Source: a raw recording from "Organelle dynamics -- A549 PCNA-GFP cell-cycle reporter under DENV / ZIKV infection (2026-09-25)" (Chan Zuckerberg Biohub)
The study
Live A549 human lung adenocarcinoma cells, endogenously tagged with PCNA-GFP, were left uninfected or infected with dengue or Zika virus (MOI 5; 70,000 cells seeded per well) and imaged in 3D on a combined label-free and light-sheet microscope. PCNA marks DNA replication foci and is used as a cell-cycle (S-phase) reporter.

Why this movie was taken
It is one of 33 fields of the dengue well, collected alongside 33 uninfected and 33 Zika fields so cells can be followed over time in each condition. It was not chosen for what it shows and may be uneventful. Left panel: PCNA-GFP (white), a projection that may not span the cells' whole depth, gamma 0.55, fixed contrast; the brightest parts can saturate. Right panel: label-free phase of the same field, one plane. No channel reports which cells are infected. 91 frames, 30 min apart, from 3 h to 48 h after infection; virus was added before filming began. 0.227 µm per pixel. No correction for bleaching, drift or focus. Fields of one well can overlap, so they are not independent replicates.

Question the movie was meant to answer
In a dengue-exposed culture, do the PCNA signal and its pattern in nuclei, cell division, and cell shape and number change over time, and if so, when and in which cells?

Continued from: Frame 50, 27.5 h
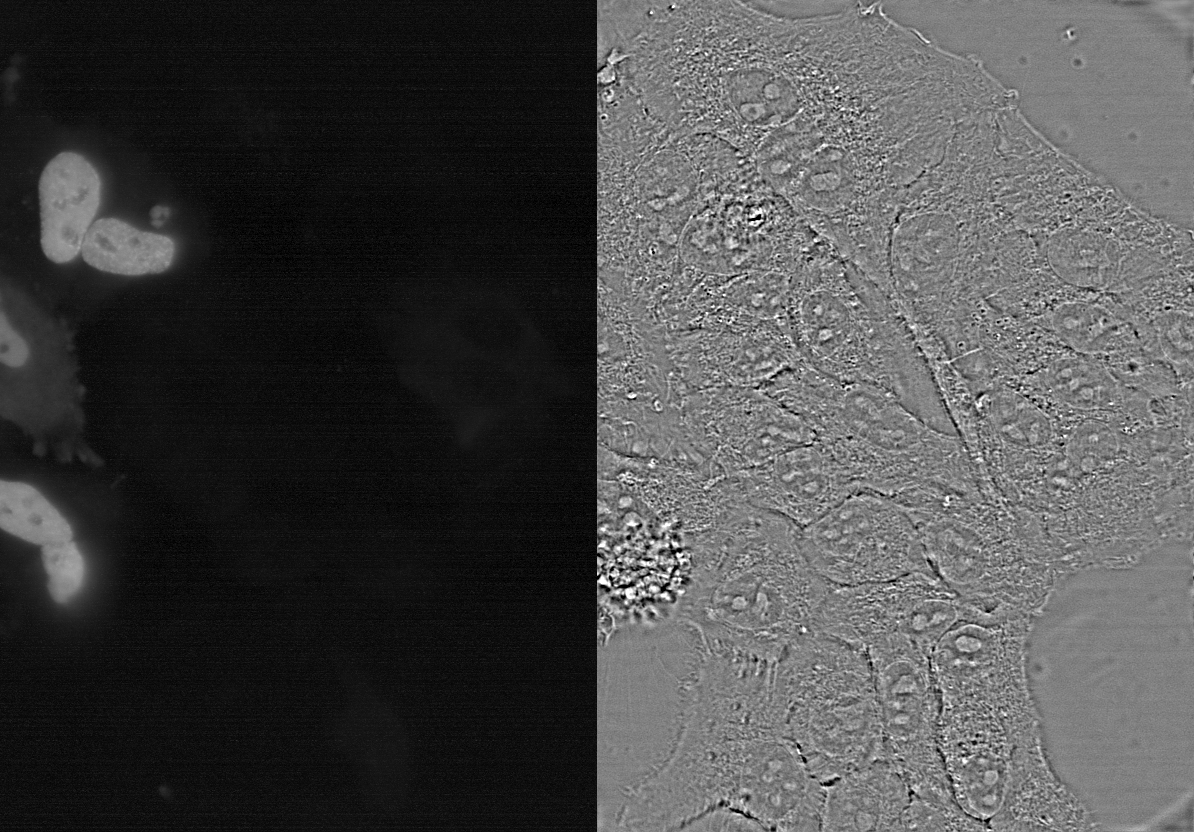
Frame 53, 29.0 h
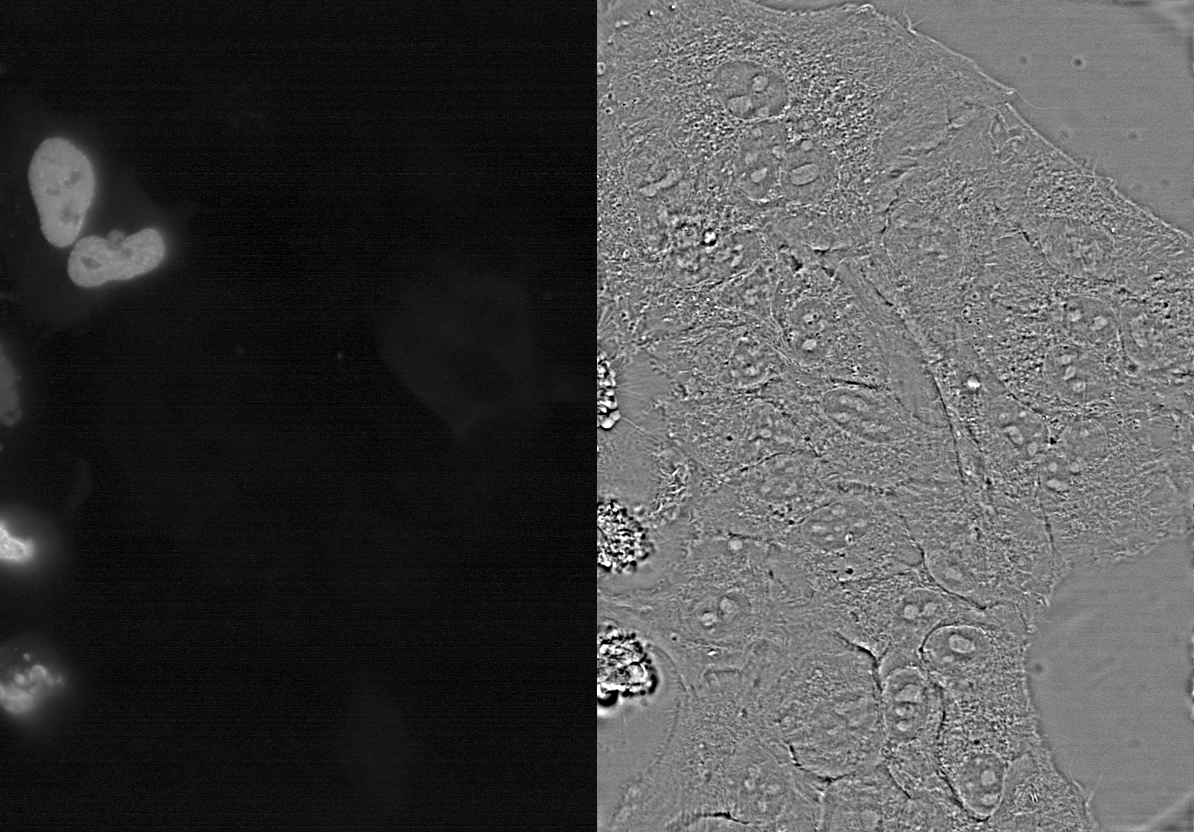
Death is spreading through the PCNA-positive cells of the lower island. The lowest cell's nucleus breaks into several bright bodies by 28.0 h and smaller fragments by 29.0 h, strengthening the apoptosis reading. Its neighbour still has a smooth, G2-like nucleus with clear nucleoli at 28.5 h, but by 29.0 h its PCNA is packed into a small, intensely bright, uneven nucleus beside a granular, collapsed cell body. Chromatin condensation probably traps or concentrates the clamp there, rather than replication restarting.

The cell from beyond the gap also pulls in abruptly between 28.5 and 29.0 h, leaving a faint cytoplasmic remnant and a dim, mottled signal at the field edge. This is probably a third collapse; another mitosis is less likely so soon after its apparent division.

These cells had different cycle histories, so no single phase explains the losses. Dengue, shared local stress or signals from dying neighbours could. The tip daughters remain intact and undivided, and surrounding GFP-poor cells stay spread.

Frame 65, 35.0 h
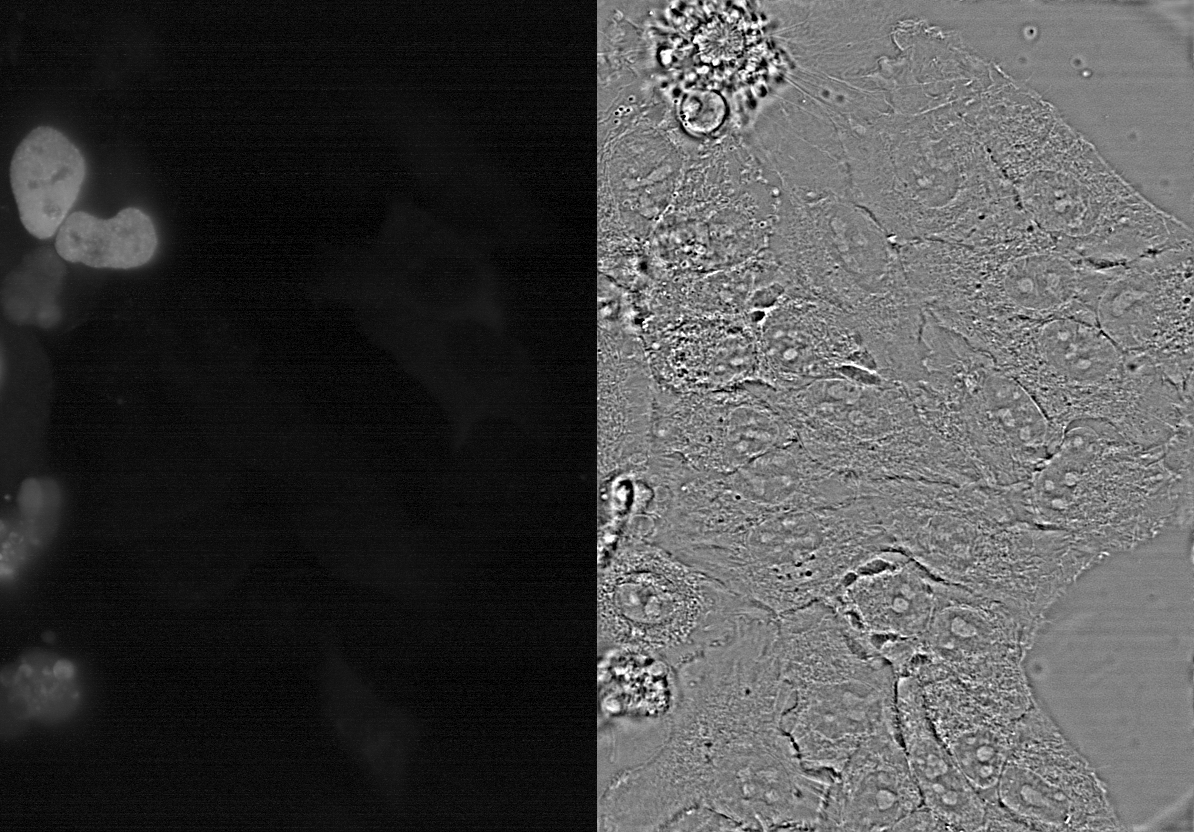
Death now reaches beyond the PCNA-positive cells, so it cannot be explained by that subset alone, yet division goes on beside it. A large, granular GFP-poor cell at the upper margin, still spread at 34.5 h, is by 35.0 h a bubbling mass on retraction fibres. Its resemblance to the earlier collapses favours death over mitosis. In the lower island, the second dying nucleus breaks into several PCNA-bright bodies by 30.0 h and smaller ones by 31.0 h, supporting apoptosis. The cell that pulled in at the field edge also becomes a bubbling body with small, round PCNA-bright pieces at 30.0-32.0 h, supporting a third death. The fragments then dim, and smooth, weakly fluorescent blebs swell from the remains, probably as membranes fail and PCNA leaks or degrades.

A GFP-poor cell in the upper sheet divides: it is round on retraction fibres at 30.5 h, two blebbing daughters at 31.0 h and nearly flat by 32.0 h.

Both tip daughters survive with diffuse PCNA and clear nucleoli, and neither divides. The first has been G2-like for about 12 h, suggesting G2 delay or arrest, but its cause is unknown.

A GFP-poor cell beside the remains contracts at 30.0 h, keeps its nucleoli and later respreads, so this was not mitosis. Dark-edged spaces open around another from 32.0 h, either vacuoles or loosened contacts. From 34.0 h a PCNA-positive cell spreads in beside the remains.

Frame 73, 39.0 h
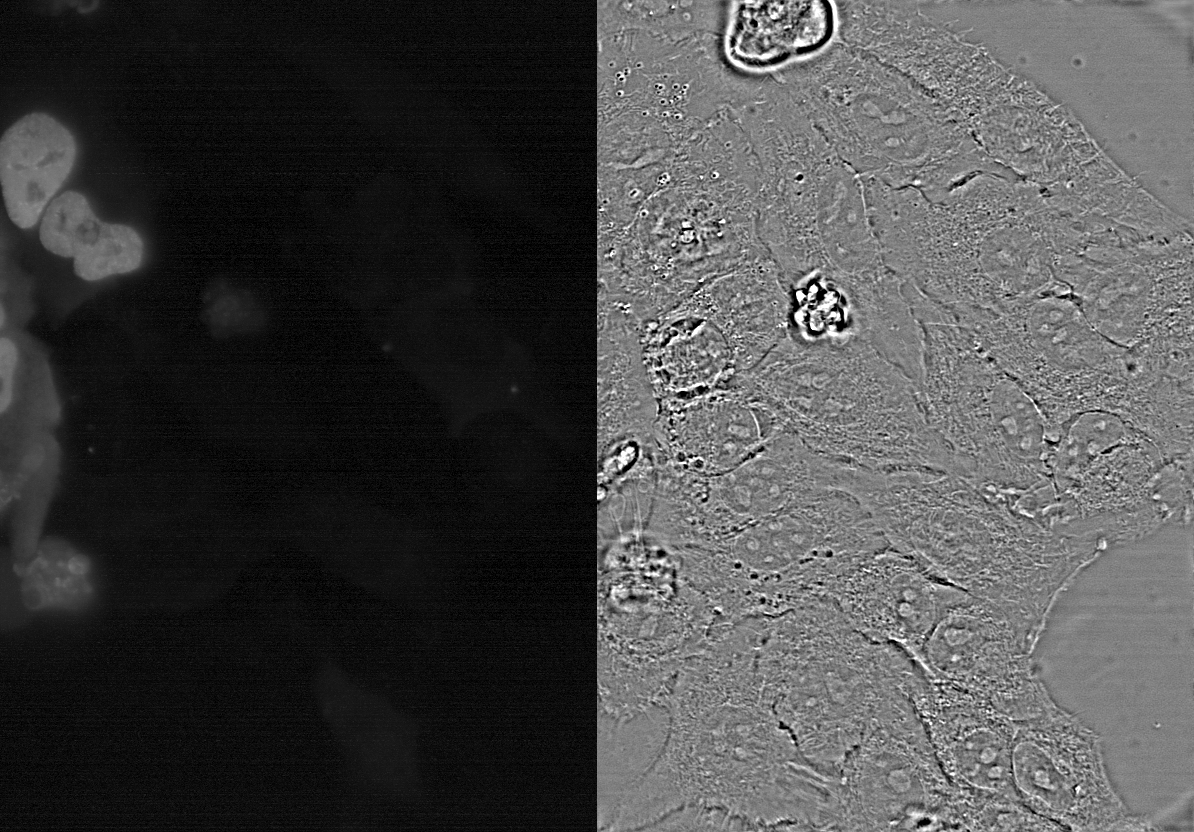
Cell loss continues among GFP-poor cells while at least one PCNA-positive cell appears to divide. A spread central cell with visible nucleoli contracts into a bubbling body at 36.0 h and shrinks to a dense, lobed remnant by 39.0 h without producing daughters, favouring apoptosis over mitosis. The sheet beneath shows no hole, so neighbours probably closed in as the cell was expelled. The dying upper cell swells into a smooth-edged blister by 38.5 h, consistent with secondary necrosis. A cell facing the gap turns coarsely granular, with dark spaces opening around its nucleus, probably from stress.

The PCNA-positive cell beside the old remains was spread at 35.0 h, is rounded on retraction fibres at 35.5 h, and has spread again by 36.0 h with a scalloped, blebbing margin. Its cytoplasmic PCNA rises about sevenfold and stays high, as it did in the tip cell's daughters, and a boundary between two such cells shows at 37.0 h, so it probably completed mitosis.

Both tip daughters survive undivided, the first G2-like for about 16 h. The second's nucleus pinches gradually into two connected lobes while retaining nucleoli and diffuse PCNA. The notch forms where the round PCNA-containing inclusion lies over the nucleus, so pressure from that body is a plausible cause; this is deformation, not mitosis.

Dark-edged spaces around the lower GFP-poor cell largely close, favouring loosened contacts over vacuoles.

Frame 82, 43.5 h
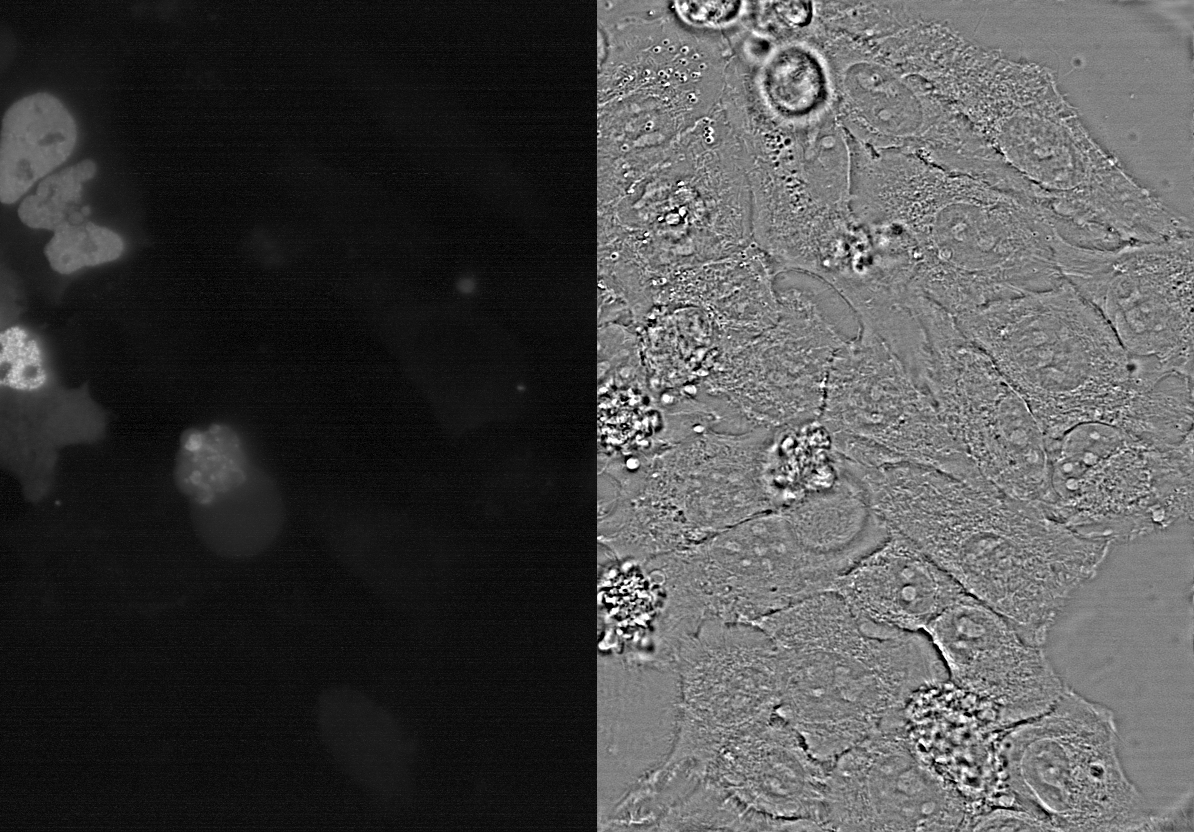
One PCNA-positive cell is probably entering S phase at about 41 h, and GFP-poor cells are still dividing, so exposure has not shut the cycle down everywhere. The surviving scalloped cell's nucleus is diffuse at 40.5 h, has foci by 41.0 h, then becomes bright and densely granular around dark nucleoli. That is about 5.5 h after its apparent mitosis, close to the first tip daughter's G1. Foci also preceded the lowest cell's death, but these have lasted at least 2.5 h in an intact nucleus, favouring replication over damage.

A central GFP-poor cell rounds at 41.0 h, forms two blebbing daughters at 41.5 h and is spreading by 42.0 h. A lower one is round on retraction fibres at 41.5 h and lies as two cells by 42.0-42.5 h.

Both tip daughters remain undivided, the first G2-like for about 20 h. The second's lobes are now barely connected and irregular, suggesting worsening nuclear deformation.

Death continues too. A new bubbling body appears beside the gap at 40.0 h, and a lower cell collapses abruptly into a granular mass at 43.5 h, probably a death, though it might yet respread. The PCNA-rich remains swell a smooth blister by 43.0 h, diffuse PCNA filling it as membranes fail, and by 43.5 h they have shifted over the central sheet, so they are loosely attached. The upper blister splits by 40.5-41.0 h, and the central remnant disperses and dims.

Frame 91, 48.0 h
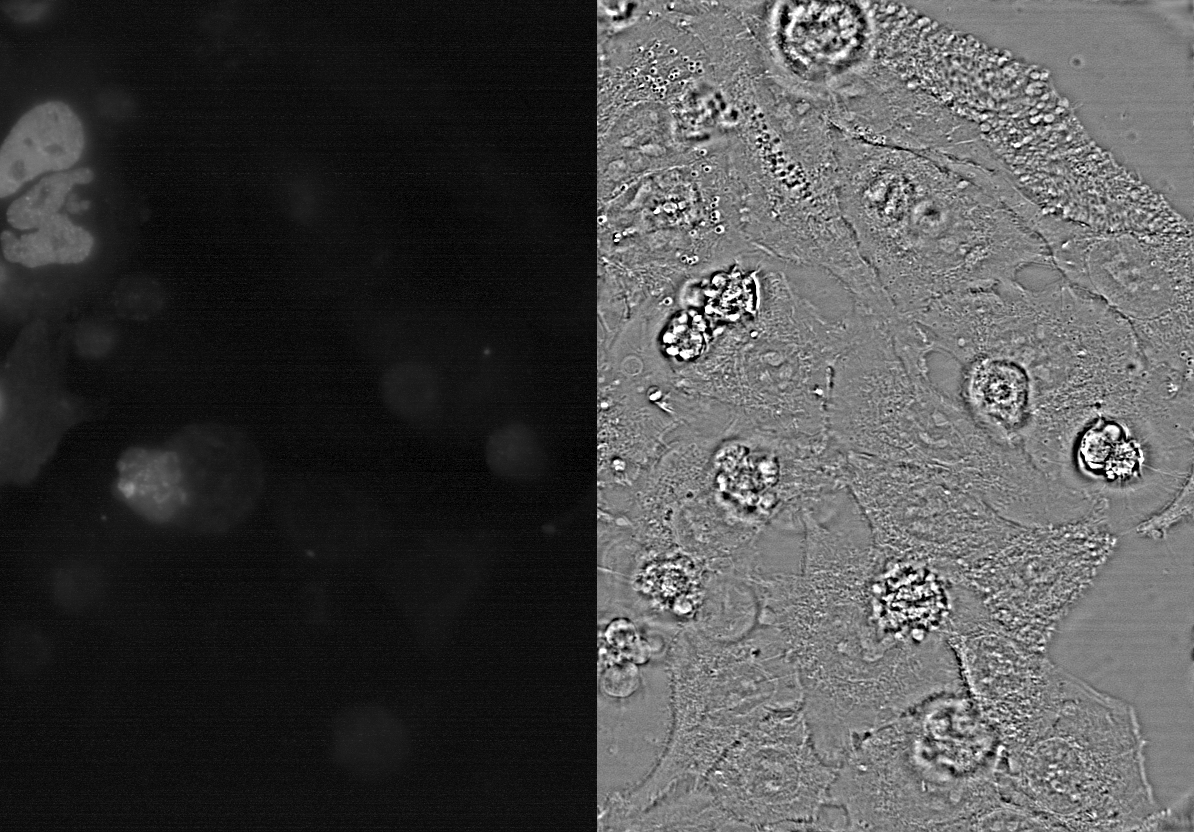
Death now accelerates among the GFP-poor cells, the strongest change in the movie so far, although other cells still divide. At least five more contract into granular or bubbling bodies: two by 44.0 h, one at 45.0 h and two by 47.0 h. The lower cell uncertain at 43.5 h shrinks further and never respreads, supporting death. These bodies stay condensed or lobed without flattening into daughters, favouring apoptosis over mitosis, though the latest need longer follow-up. Neighbours cover most of the vacated space.

Two GFP-poor cells complete mitosis. One beside the open space is round on retraction fibres at 44.5 h, two cells at 45.0 h and spread by 45.5 h. The upper-margin cell draws into a spindle at 45.0 h, is two rounded bodies at 45.5 h and respreads as granular daughters by 46.0 h.

The scalloped cell still has PCNA foci at 46.5 h, strengthening the S-phase reading before its nucleus largely leaves view. Both tip daughters survive undivided, the first G2-like for about 25 h; the second's lobes become more convoluted. The old PCNA-rich remains dim, probably through leakage or degradation.

Staggered deaths in a well exposed to virus fit late dengue cytotoxicity. Two uninfected fields imaged the same way keep mostly spread cells, with condensed bodies rare to 48 h, which argues against imaging stress alone; but infection is unmarked and two fields are few.

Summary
These A549 cells replicated DNA and divided throughout, but from 27.5 h many also died. PCNA gathers at replication forks and disperses when clamps unload, so foci mark S phase and smooth nuclei G1 or G2. At 3.0 h one cell was in late S phase; it divided by 6.5 h. Its daughters began replicating at about 12.5 and 15.5 h; the lowest cell of the lower island began at 9.0 h and its upper neighbour at 11.5 h. GFP-poor cells divided from 7.0 h to at least 45.5 h. The first daughter became G2-like by 22.5-23.0 h and its sister at about 24 h; neither had divided by 48 h, and the sister's nucleus became lobed. The two lower cells collapsed with condensed, then fragmenting nuclei at 27.5 and 29.0 h, probably by apoptosis, and a third PCNA-positive cell at 29.0 h. Losses reached GFP-poor cells by 35.0 h and accelerated from 43.5 h, while neighbours spread over much of the vacated space. Another PCNA-positive cell probably divided at 35.5 h and entered S phase near 41 h, so the cycle had not stopped everywhere.

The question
The movie answers partly. PCNA pattern, shape and survival all change; division does not stop. The 3.0, 16.0 and 23.5 h frames show foci forming, redistributing and fading in PCNA-positive cells. After 23.5 h, GFP-poor cells still divide clearly at about 31.0, 41.5, 42.0, 45.0 and 45.5 h, while both tip daughters do not. The 35.0 and 48.0 h frames show dying cells, first PCNA-positive and later mostly GFP-poor, and the sister's misshapen nucleus. Divisions and deaths overlap and cells cross the field edges, which prevents an exact count. In two uninfected fields condensed bodies stay rare to 48 h, whereas another field of the dengue well also accumulates many, so the deaths probably relate to exposure. Infection is unmarked and few cells carry readable PCNA, so a viral marker and more fields are needed to tie any one event to dengue.

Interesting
1. Both tip daughters stay undivided, the first for about 25 h, although their mother's G2 lasted about two hours and six uninfected cells divided within about 1.5-5.5 h of losing their foci. This could reflect checkpoint arrest. One nucleus also becomes deeply lobed without visible mitosis, the notch forming where a round PCNA-containing inclusion overlies it, so the lobing may be mechanical and separate. I am fairly sure of the delay, unsure of its cause. Cyclin B1, γH2AX and lamin staining, with DNA content, would test it.

2. The lowest cell's smooth, G2-like nucleus gained PCNA foci and a bright rim at 27.0 h, half an hour before collapse. This could be repair loading or early chromatin condensation; one cell supports it, so confidence is low. Faster imaging with a chromatin marker, a caspase reporter and EdU pulses could separate these.

3. The two lower-island cells spent about 15 and 13 h in S phase and died within about 3-4 h of finishing, whereas the tip daughters took about 10 and 8 h and survived; one uninfected cell took about 11 h. Replication stress could link length and death, but four neighbours may agree by chance. Comparing S-phase length with fate across all conditions, plus pCHK1 and viral NS3 staining, would test this.

